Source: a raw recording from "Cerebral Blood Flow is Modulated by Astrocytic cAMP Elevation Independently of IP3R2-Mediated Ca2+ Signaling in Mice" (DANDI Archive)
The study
The authors ask whether raising cAMP in mouse cortical astrocytes changes blood vessel diameter, and whether that needs calcium release through the IP3 receptor type 2. bPAC, a bacterial adenylyl cyclase that makes cAMP under blue light, is expressed in astrocytes by AAV. Control mice, IP3R2 knockouts, startle and whisker stimulation are comparisons.

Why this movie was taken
It is one of many recordings, not chosen for its content and possibly uneventful. A 10-week male C57BL/6j bPAC mouse under ketamine-xylazine receives a 25 ms blue-light pulse, expected at about 14 s; this time comes from the study's other recordings and is not stored in this file. One-photon macroscope view of somatosensory cortex from above. Left: fluorescence of a red astrocytic calcium indicator (brighter when calcium rises); vessels are dark, single cells unresolved. Right: smoothed change from the first 14 s, mid-grey none, white +20%, black -20%. Blood volume, movement and bleaching also alter brightness; none is corrected. Excerpt of raw frames 255-704 of 1600, three averaged per frame (about 0.6 s), 0 to 89.4 s. Scale not recorded; view may be rotated or mirrored.

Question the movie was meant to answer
Does fluorescence over the cortex, or the appearance of its vessels, change after the expected pulse, and if so when, where and in which direction?

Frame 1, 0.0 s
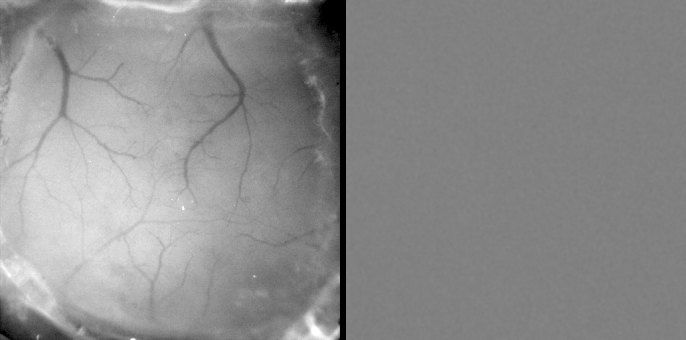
The cortex here is at rest, its astrocytes holding a steady population-level calcium signal before the expected pulse. Astrocytes tile the tissue, contact synapses with their fine processes and wrap vessels with endfeet, so they can sense neuromodulators and influence vascular tone. Their best-known calcium route runs from Gq-coupled receptors through IP3 to IP3R2 on the endoplasmic reticulum. bPAC enters elsewhere: blue light should make it convert ATP to cAMP inside the astrocytes, and the experiment asks whether that alone changes vessel diameter and whether IP3R2 calcium release is needed.

The indicator's glow pools many unresolved astrocytes, and its unevenness across the window probably reflects expression, illumination and overlying tissue more than calcium differences. Branching pial vessels cross it as dark trees because haemoglobin absorbs light and blood lacks indicator; arteries and veins cannot be assigned securely from this view. Their calibre sets the starting point for any dilation or constriction.

The change map is almost uniformly neutral, with no local calcium event or vessel outline, though it is measured against a baseline that includes this moment. Quiet is plausible under ketamine-xylazine, since xylazine reduces noradrenaline release and anaesthesia suppresses astrocytic calcium in other studies.

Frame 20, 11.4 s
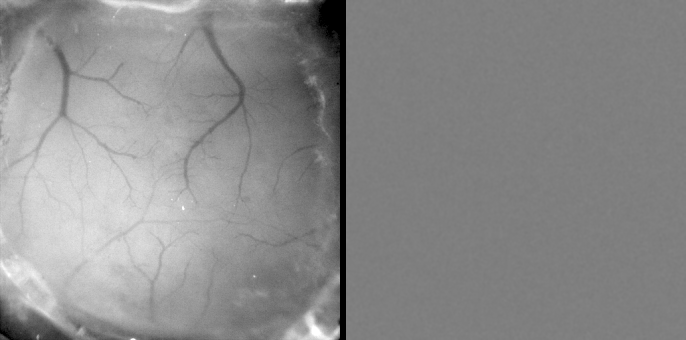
The astrocyte population stays at rest up to 11.4 s, just before the expected pulse: the change map remains neutral across the cortex, with no calcium wave, local flash or steady drift above its grain. The pial vessels keep the same course and apparent calibre, and none emerges as an outline in the map, so neither a sizeable blood-volume change nor tissue movement is evident.

This steadiness suggests that calcium release and clearance are balanced at the population level, and that the imaging light itself is not driving a visible response through bPAC. It does not mean every astrocyte is silent, since brief events in single processes or endfeet would be averaged away, and small vasomotion could go unresolved. Because these seconds also define the baseline, slow changes are partly hidden, but a rapid departure after the pulse should stand out clearly.

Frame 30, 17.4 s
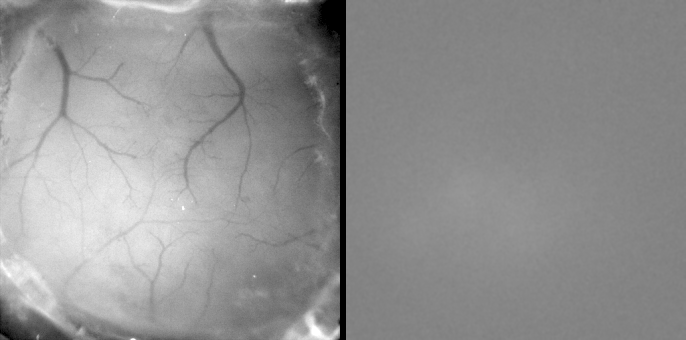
The astrocytes in the central cortex are probably beginning a shared calcium rise. Indicator fluorescence stays at baseline through the expected pulse and until about 16 s, then by 17.4 s lifts by a few per cent in a broad, soft-edged patch around the distal ends of the large pial branches, with a fainter lift in the tissue around it.

A lag of roughly 2-3 s, if the pulse came on time, would leave room for bPAC to build up cAMP and for a downstream step to raise calcium. It argues against a direct optical effect of the flash on the indicator, which should appear at once. Whether IP3R2 supplies this calcium cannot be read here, and a spontaneous event remains possible.

The patch crosses vessels without outlining them, and their calibre looks unchanged, so no vascular response is resolved yet. Reduced blood absorption could also brighten tissue. Its position may reflect where light or bPAC expression is strongest.

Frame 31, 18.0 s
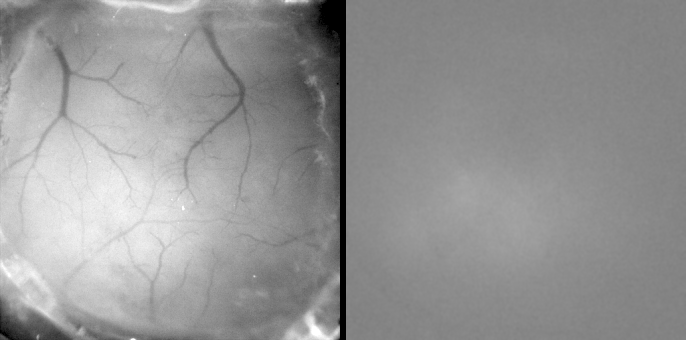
The astrocytes' shared calcium rise is gathering strength, which supports the earlier reading of a true onset rather than a flicker. Within 0.6 s, indicator fluorescence in the central patch climbs from a few per cent to roughly 5% above baseline, with a weaker lift in the tissue around it.

The patch brightens mostly in place, strongest in two merging areas: one between the distal branches of the two large pial trees, the other just beyond the tips of one. No front sweeps outward, so many astrocytes are probably answering a common drive, such as bPAC-made cAMP or a neuromodulator, rather than passing a slow wave from cell to cell. The unevenness may reflect differences in light dose, expression or astrocyte excitability. Such a quick climb would fit release from internal stores, but calcium entry could look the same.

The pial vessels keep their apparent calibre and leave no outline in the map, so the fluorescence rise precedes any resolvable vascular change.

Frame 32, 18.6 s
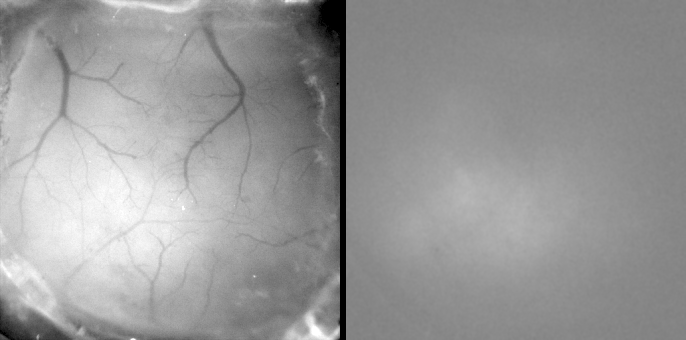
The astrocytes are still raising calcium together, and the rise shows no sign of slowing. In 0.6 s the indicator at the strongest sites climbs from about 5% to roughly 7-8% above baseline, and a third, weaker area emerges among the fine terminal branches of one large pial tree, merging with the two already active. Because these areas strengthen in place while the tissue between them fills in, astrocytes there are probably crossing a release threshold at slightly different times under a common drive.

Continued climbing long after a 25 ms flash would fit cAMP acting through slower downstream steps. In other cell types, PKA can sensitise IP3 receptors, and calcium itself promotes further release, but neither step is visible here.

The pial vessels still show no clear calibre change or map outline. Dilation would add absorbing blood and tend to darken the tissue, so it does not readily explain this brightening; a fall in blood volume could contribute.

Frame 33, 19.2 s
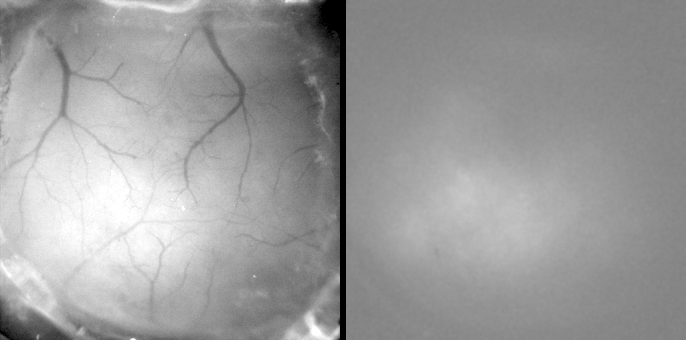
The astrocytes keep building their shared calcium signal, and recruitment is now joining the separate sites into one active territory. In 0.6 s the indicator at the strongest site rises from about 7-8% to roughly 9-10% above baseline. The weaker area among the terminal branches of one pial tree catches up, and the tissue between sites fills in. The rise has not clearly slowed, so calcium delivery to the astrocyte cytosol probably still outpaces pumping by SERCA and the plasma-membrane pumps, although indicator kinetics could smooth an earlier turning point.

The surrounding cortex lifts more faintly, which may mean that fewer astrocytes respond there, or that light scatters from the active core.

One small spot along a thin oblique vessel lags behind its surroundings, as it did 0.6 s ago. Local blood absorption, a small calibre change or slight movement could explain it. The large pial vessels still show no clear calibre change or outline, so a general vascular response remains unresolved.

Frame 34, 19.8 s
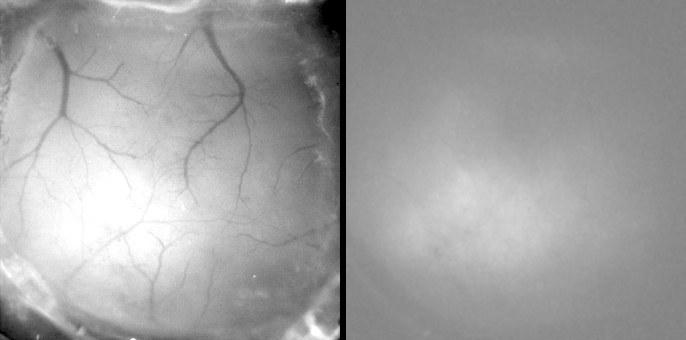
The astrocytes' calcium rise is still steepening: in 0.6 s the indicator at the strongest site goes from about 9-10% to roughly 12-13% above baseline, a step at least as large as the one before. A climb that has not slowed some 5-6 s after the expected pulse would suit a self-reinforcing step, such as calcium promoting its own release from stores, or cAMP effects still building. Fluorescence cannot separate these.

The three active areas now form nearly one territory, and the flanking cortex brightens with it, including faint tissue well outside the core. That wider lift could mean weaker or later recruitment of astrocytes there, although scattered light contributes. Tissue beside the large pial branch nearest the core still lags, perhaps because fewer astrocytes there respond or blood masks them.

The dark spot on the thin oblique vessel persists, but it remains too small and isolated to call dilation. The large pial vessels keep their apparent calibre.

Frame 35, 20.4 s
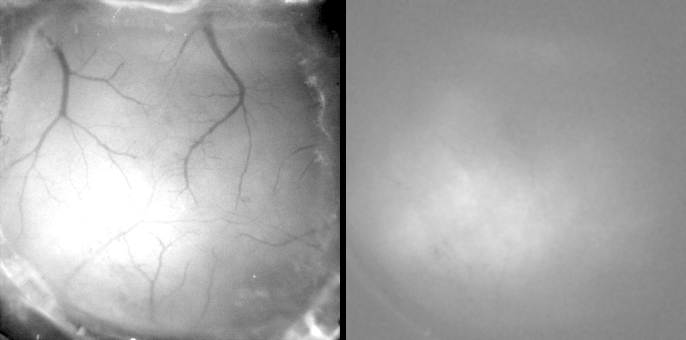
The astrocytes are still loading calcium, but the rise has passed its fastest phase, and the lagging parts of the active territory are catching up with its peak. Over 0.6 s the indicator at the strongest site goes from about 13% to roughly 15% above baseline, a gain of about 2% against 2.6% in the step before. Pumps are probably beginning to catch up with calcium delivery, although fading release would look the same.

The core broadens and evens out, and cortex on both flanks lifts with it. Recruitment of less excitable or less strongly driven astrocytes would explain this, with scattered light adding to it.

Faint dark threads now appear in the map along the distal part of the large pial branch beside the core and along a fine vessel on the opposite flank. Over each vessel the rise is smaller by roughly a tenth than in the tissue beside it, as expected where non-fluorescent blood crosses brightening tissue. The large vessels have not widened by more than about 1%, so the threads are not evidence of dilation.

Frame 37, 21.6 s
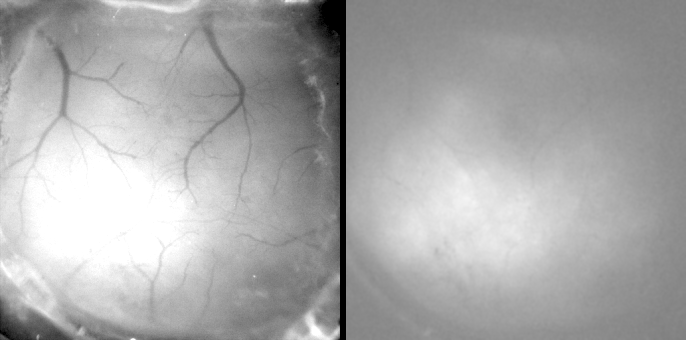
The astrocytes' calcium rise is slowing as it nears its highest level so far: over 1.2 s the indicator at the strongest sites gains only about 2%, to roughly 17% above baseline, mostly in the first half. Pumping into stores and out of the cells is probably catching up with calcium delivery, though partial store depletion or reduced receptor opening would look similar. Display clipping hides the core in the raw view, but the map still shows texture there. The weaker area among the terminal branches of one pial tree gains about 3%, more than the centre, and both flanks brighten, so weaker or later astrocytes are still joining.

The large pial branch beside the core now shows a longer thin dark line, reaching back toward its branch point where the calcium rise is weak, and the trunks of both trees show the same faintly. The line deepens with the brightening of the tissue around it, while the trunks keep their width to about 1%. That fits blood lacking indicator and showing less change than the tissue, and gives no support for dilation, though a change below about 1% or in unresolved vessels could be missed.

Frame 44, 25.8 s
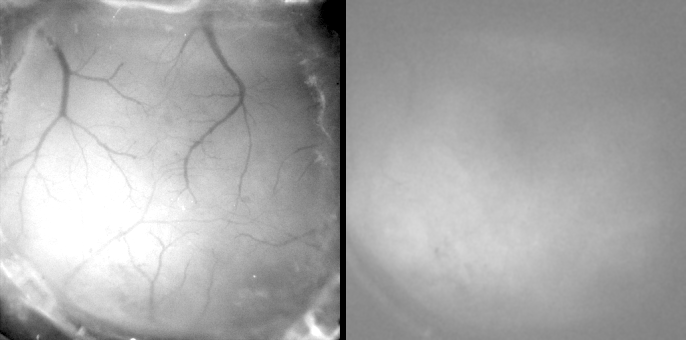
The astrocytes' shared calcium rise has peaked and is now reversing, so clearance outpaces calcium delivery across the active territory. Indicator fluorescence at the centre holds near 17% above baseline until about 22.8 s, then falls to roughly 12% by 25.8 s. This fall is slower than the steep part of the rise, which would suit pumping by SERCA and plasma-membrane pumps against fading release, although indicator unbinding also sets the pace.

The astrocytes do not turn over together. The centre peaks first, at about 22.2 s, most of the cortex near 23.4 s, and the outer flank beside one large pial tree near 24.0 s. From about 24.6 s the strongest signal therefore lies among that tree's terminal branches, still near 13%, no longer at the centre. Later or longer release in more weakly driven astrocytes would explain this lag of 1-2 s; signalling spreading outward between cells is also possible. Waning cAMP, store depletion or receptor inactivation could each end the release.

The thin dark lines along the large vessels weaken as the tissue dims, and vessel width stays unchanged, so they reflect contrast against brighter tissue and not a dilation that outlasts the calcium rise.

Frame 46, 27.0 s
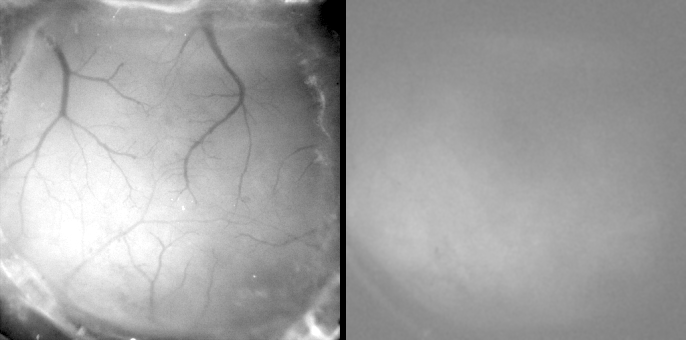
The astrocytes are still clearing their shared calcium load, with no second release to interrupt the decline. Indicator fluorescence over the former centre falls in two similar steps, from roughly 12% to about 9% above baseline over 1.2 s. That is at least as fast as the average fall since the peak, so the decay is not yet levelling off. Fading release would let SERCA and plasma-membrane pumps lower calcium at this pace, but slow indicator unbinding or added blood absorption could also shape it.

Recovery runs ahead at the centre. The astrocytes that rose first and highest are no longer the most elevated: the strongest signal, about 10.5%, sits among the terminal branches of one large pial tree, and the flank beyond it keeps most of its peak. The active territory therefore changes shape as it dims, probably because release there began and ended later.

The small dark spot on the thin oblique vessel fades in step with its surroundings, which favours local contrast over a lasting dilation. The large pial vessels keep their calibre, so the dimming has no resolved vascular counterpart; a diffuse increase in capillary blood would not show as one.

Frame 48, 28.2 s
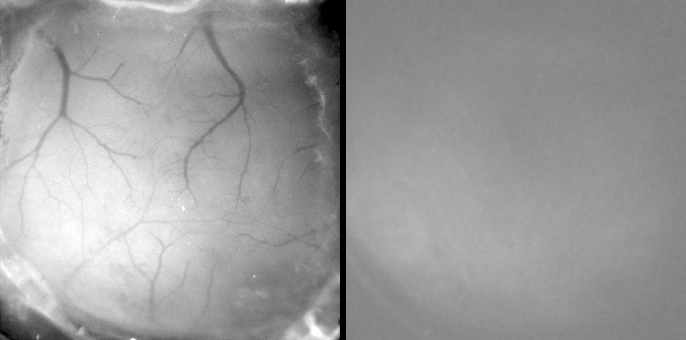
The astrocytes have now cleared more than half of their peak calcium rise, and pumping still outpaces any remaining release. Over 1.2 s the indicator over the former centre falls from about 9% to roughly 6%, and at the now strongest site, among the terminal branches of one pial tree, from about 10.5% to 8%. The losses nearly match those of the previous 1.2 s, so the fall remains close to linear. The centre crossed half of its peak about 4-5 s after its decline began, close to the 4 s it took from half-rise to peak. A brief shared release that is then shut off would explain this, although indicator unbinding sets part of the pace.

The outer flank beside that tree reaches half of its peak only now or shortly after, roughly 1 s or more behind the centre. No cortex has dropped clearly below baseline. This fits calcium returning toward rest, but does not exclude some added blood absorption.

The dark spot on the thin oblique vessel is fading in proportion to the tissue around it, and the large pial vessels keep their calibre, so no delayed dilation is resolved.

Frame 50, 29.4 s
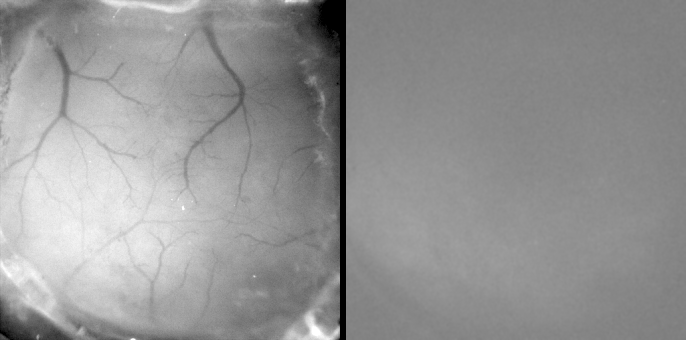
The astrocytes are nearing rest, but their recovery has not yet slowed. Over 1.2 s the indicator over the former centre falls from roughly 6% to a little over 3% above baseline, and at the strongest site from about 8% to 5%. Each of the last three 1.2 s steps removed a similar amount, close to 3%, so the fall is nearly linear and the fraction lost per step is growing. Pumps working alone on a falling load should slow as the load shrinks. Release that is still fading, pumps running near capacity, or a separate dimming process starting underneath would each keep the decline straight.

What remains is a shallow, diffuse elevation, strongest among and beyond the distal branches of one large pial tree. Those astrocytes peaked slightly lower than the centre but later, so their recovery is delayed, not merely starting from a higher load.

The dark spot on the thin oblique vessel is now barely distinguishable. The large pial vessels keep their apparent calibre, and tissue has not dropped clearly below baseline, so neither lasting dilation nor a strong late gain in blood volume is evident.

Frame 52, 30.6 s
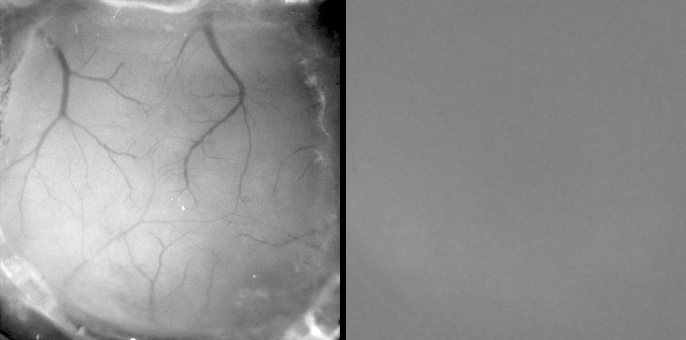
The astrocytes have almost returned to resting calcium, and their recovery is only now beginning to slow. Over 1.2 s the indicator at the strongest site falls from about 5% to roughly 3% above baseline, and over the former centre from a little over 3% to between 1 and 2%. That is a loss of about 2%, against nearly 3% in earlier steps, as expected once little release remains.

The residual elevation is faint and broad, strongest beyond the distal branches of one large pial tree, and no second rise starts elsewhere.

Calcium recovery need not mean that cAMP has gone. In neurons, the cAMP response to a brief bPAC pulse peaks within about 1-2 s and halves in about 10 s (PMC8522238); similar kinetics here would leave some cAMP, well below its peak, though this indicator does not report it. Falling drive, store depletion and receptor inactivation could therefore all have helped to end the calcium event.

The large pial vessels keep their apparent calibre and leave no outline in the now nearly even map, so no late vascular response is resolved.

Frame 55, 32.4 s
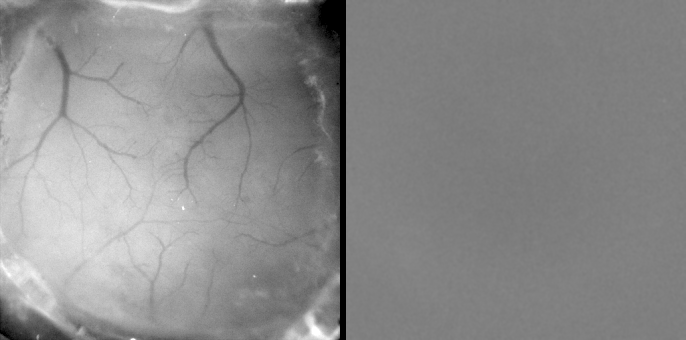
The astrocytes have essentially returned to their resting calcium level, about 16 s after the rise began. Over 1.8 s the faint residual elevation fades from roughly 2-3% to at most about 1% above baseline, lingering longest beyond the distal branches of one large pial tree. No second release interrupts this, so calcium delivery and clearance are probably back in balance.

The central cortex between the large trees, part of the former active core, now looks marginally darker than baseline, by perhaps 1%. This develops smoothly, but it is close to the limit of what the map can show. A delayed, diffuse gain in absorbing blood would produce it, as would bleaching or calcium pumped slightly below rest. If it deepens in the next seconds, a real undershoot or a blood-volume change becomes more likely.

The pial vessels keep their apparent calibre and leave no outline, so any such gain would have to lie in vessels too small to resolve.

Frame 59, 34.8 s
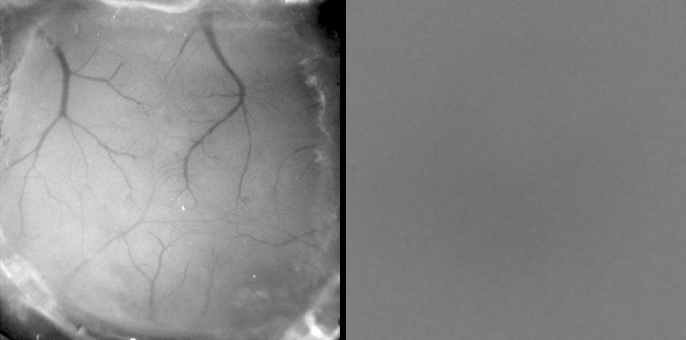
The cortex is now dropping below its resting fluorescence, so the faint darkening noted at 32.4 s is a real trend. Over 2.4 s the former active core goes from about 1% to roughly 2% below baseline, and the last residual brightness beyond the pial branches disappears. The dip is broad and smooth, deepest around and just beyond the distal tips of the large pial branch, and shallower in the surrounding tissue.

Its overlap with the calcium response suggests an aftermath of that event. Astrocytes may be holding calcium slightly below rest, with pumps still active while depleted stores release less. Alternatively, delayed dilation of unresolved capillaries and arterioles would add absorbing blood. Bleaching alone fits poorly, since the first 14 s showed no such drift and the loss is uneven.

The pial vessels keep their apparent calibre and leave no outline, so the vascular explanation remains unconfirmed.

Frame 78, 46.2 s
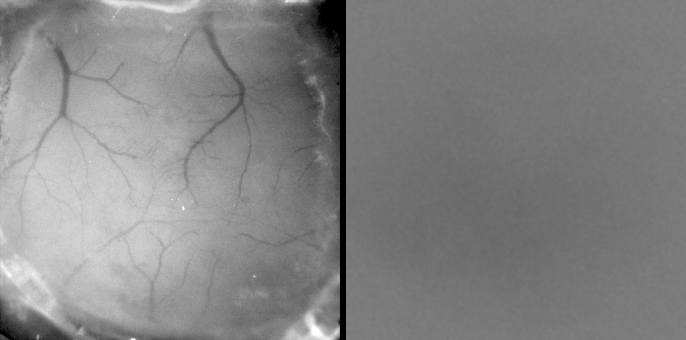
The cortex settles into a sustained, shallow undershoot instead of returning straight to rest. The loss deepens from about 2% to roughly 3% below baseline by 41-43 s, then holds with little further change to 46.2 s. It also broadens from the tips of the large pial branch into tissue beyond the other large tree, until the deficit closely mirrors the earlier calcium rise: cortex that rose most now sits lowest, by about a sixth of its former gain.

That match ties the undershoot to the response. Astrocytes may be keeping calcium slightly below rest while SERCA refills stores and release stays suppressed; in some other cell types, PKA speeds SERCA, so lingering cAMP could contribute. A slow gain of blood in unresolved vessels near the most active astrocytes would look similar. The levelling off and the pattern argue against steady bleaching as the main cause.

No second calcium rise appears. The pial vessels keep their width. At most a very faint lighter outline marks them, the reverse of the earlier dark lines, because fluorescence over blood falls less than in tissue, so surface dilation is not evident, though small or deeper changes remain possible.

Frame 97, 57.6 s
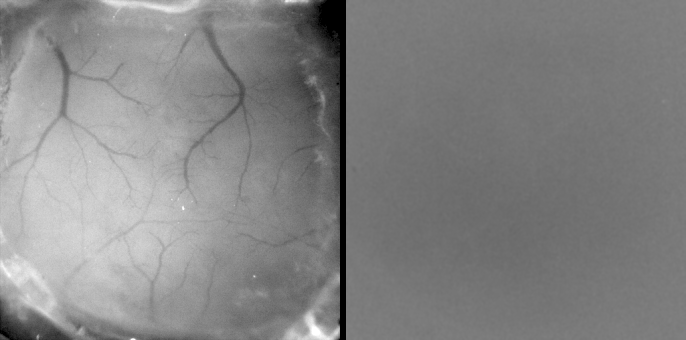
The cortex holds its shallow undershoot through 57.6 s instead of returning to rest, with the broad central loss staying near 2-3% below baseline. At most it eases slightly on the flank beyond the tips of one large pial tree, by an amount close to the flicker between frames.

A plateau lasting more than 10 s suggests a new balance, not a continuing fall. Astrocytes may be holding calcium slightly below rest while stores refill or release stays suppressed, or unresolved small vessels may be carrying slightly more blood. Bleaching may add to it, but continued bleaching at a steady rate should have deepened the loss.

No second calcium event appears, so any lingering cAMP is not sufficient to trigger another visible release. The large pial vessels keep their apparent calibre. Faint lighter traces near the distal pial branches are too weak to read as constriction, and could reflect slight movement or less dimming over vessels than over tissue.

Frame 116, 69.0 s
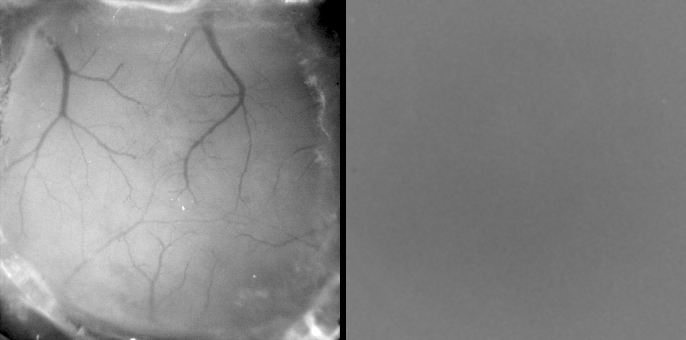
The cortex did not visibly change state: its shallow undershoot persists through 69.0 s, still about 2-3% below baseline over the former active territory and the tissue beyond it. Any easing is no larger than the flicker between frames.

The deficit has now held for over 25 s, longer than the calcium rise and recovery together, and it still follows the map of the earlier response, deepest where calcium rose most. Bleaching of the whole field alone would not be expected to start with the recovery and keep that pattern. Slow store refilling or suppressed release in the responding astrocytes, or a lasting small gain of blood in unresolved vessels near them, fit better, and this signal cannot separate those two.

The astrocytes show no second shared calcium event, so the response remains a single transient. The large pial vessels keep their width, and the faint lighter traces along them are unchanged. They scale with the dimming of the surrounding tissue, which gives no support for constriction.

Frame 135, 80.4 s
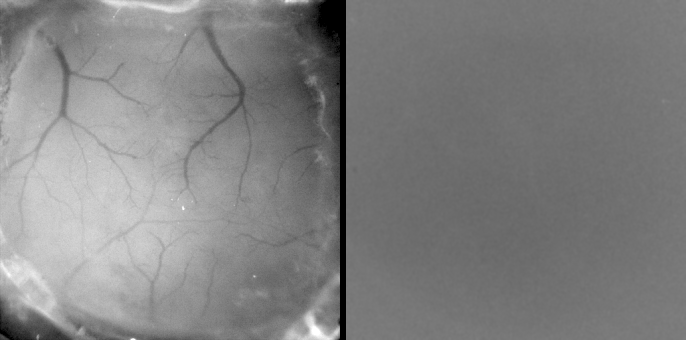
The cortex stays in its shallow undershoot through 80.4 s, with no second shared calcium event and no return to baseline. The loss remains about 3% below rest over the former active territory. A further dimming of about 0.3% has been added almost evenly across the whole view, including the margin of the window where astrocytes hardly responded.

Two components therefore seem to overlap. The deficit tied to the calcium response persists where the astrocytes rose most and is not deepening. The small even loss points to something shared across the field, such as slow bleaching or a change in illumination, more than to calcium or blood in the responding tissue. Any cAMP left is not driving another visible release, although most of it has probably been degraded by phosphodiesterases this long after a brief pulse.

The large pial vessels keep their width, so late surface dilation or constriction is still not resolved.

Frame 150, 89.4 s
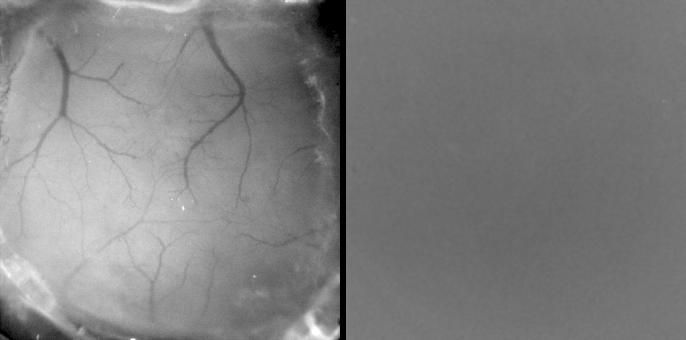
The cortex ends the excerpt still in its undershoot, with no second shared calcium event among its astrocytes. The view has dimmed by about another 0.5% since 80 s, almost evenly and including the window margin, taking the former active territory to about 3.5% below baseline. So even a loss suggests slow bleaching or drifting illumination, not a new change in the astrocytes. Faint light traces remain along the large pial trees without displacement or a change in width, and do not indicate constriction.

The astrocytes therefore gave one transient: a rise from about 16 s, a peak near 17% by about 22 s, and recovery by about 32 s. That timing is compatible with bPAC-made cAMP leading to calcium release, but without a dark control or an IP3R2 knockout here, neither the cause nor the calcium source is established. Most of the undershoot still follows the earlier response map, so calcium held below rest or slightly more blood in unresolved vessels explains it better than bleaching alone. The large pial vessels showed no widening or narrowing beyond about 1%, though smaller or deeper dilation could have been missed.

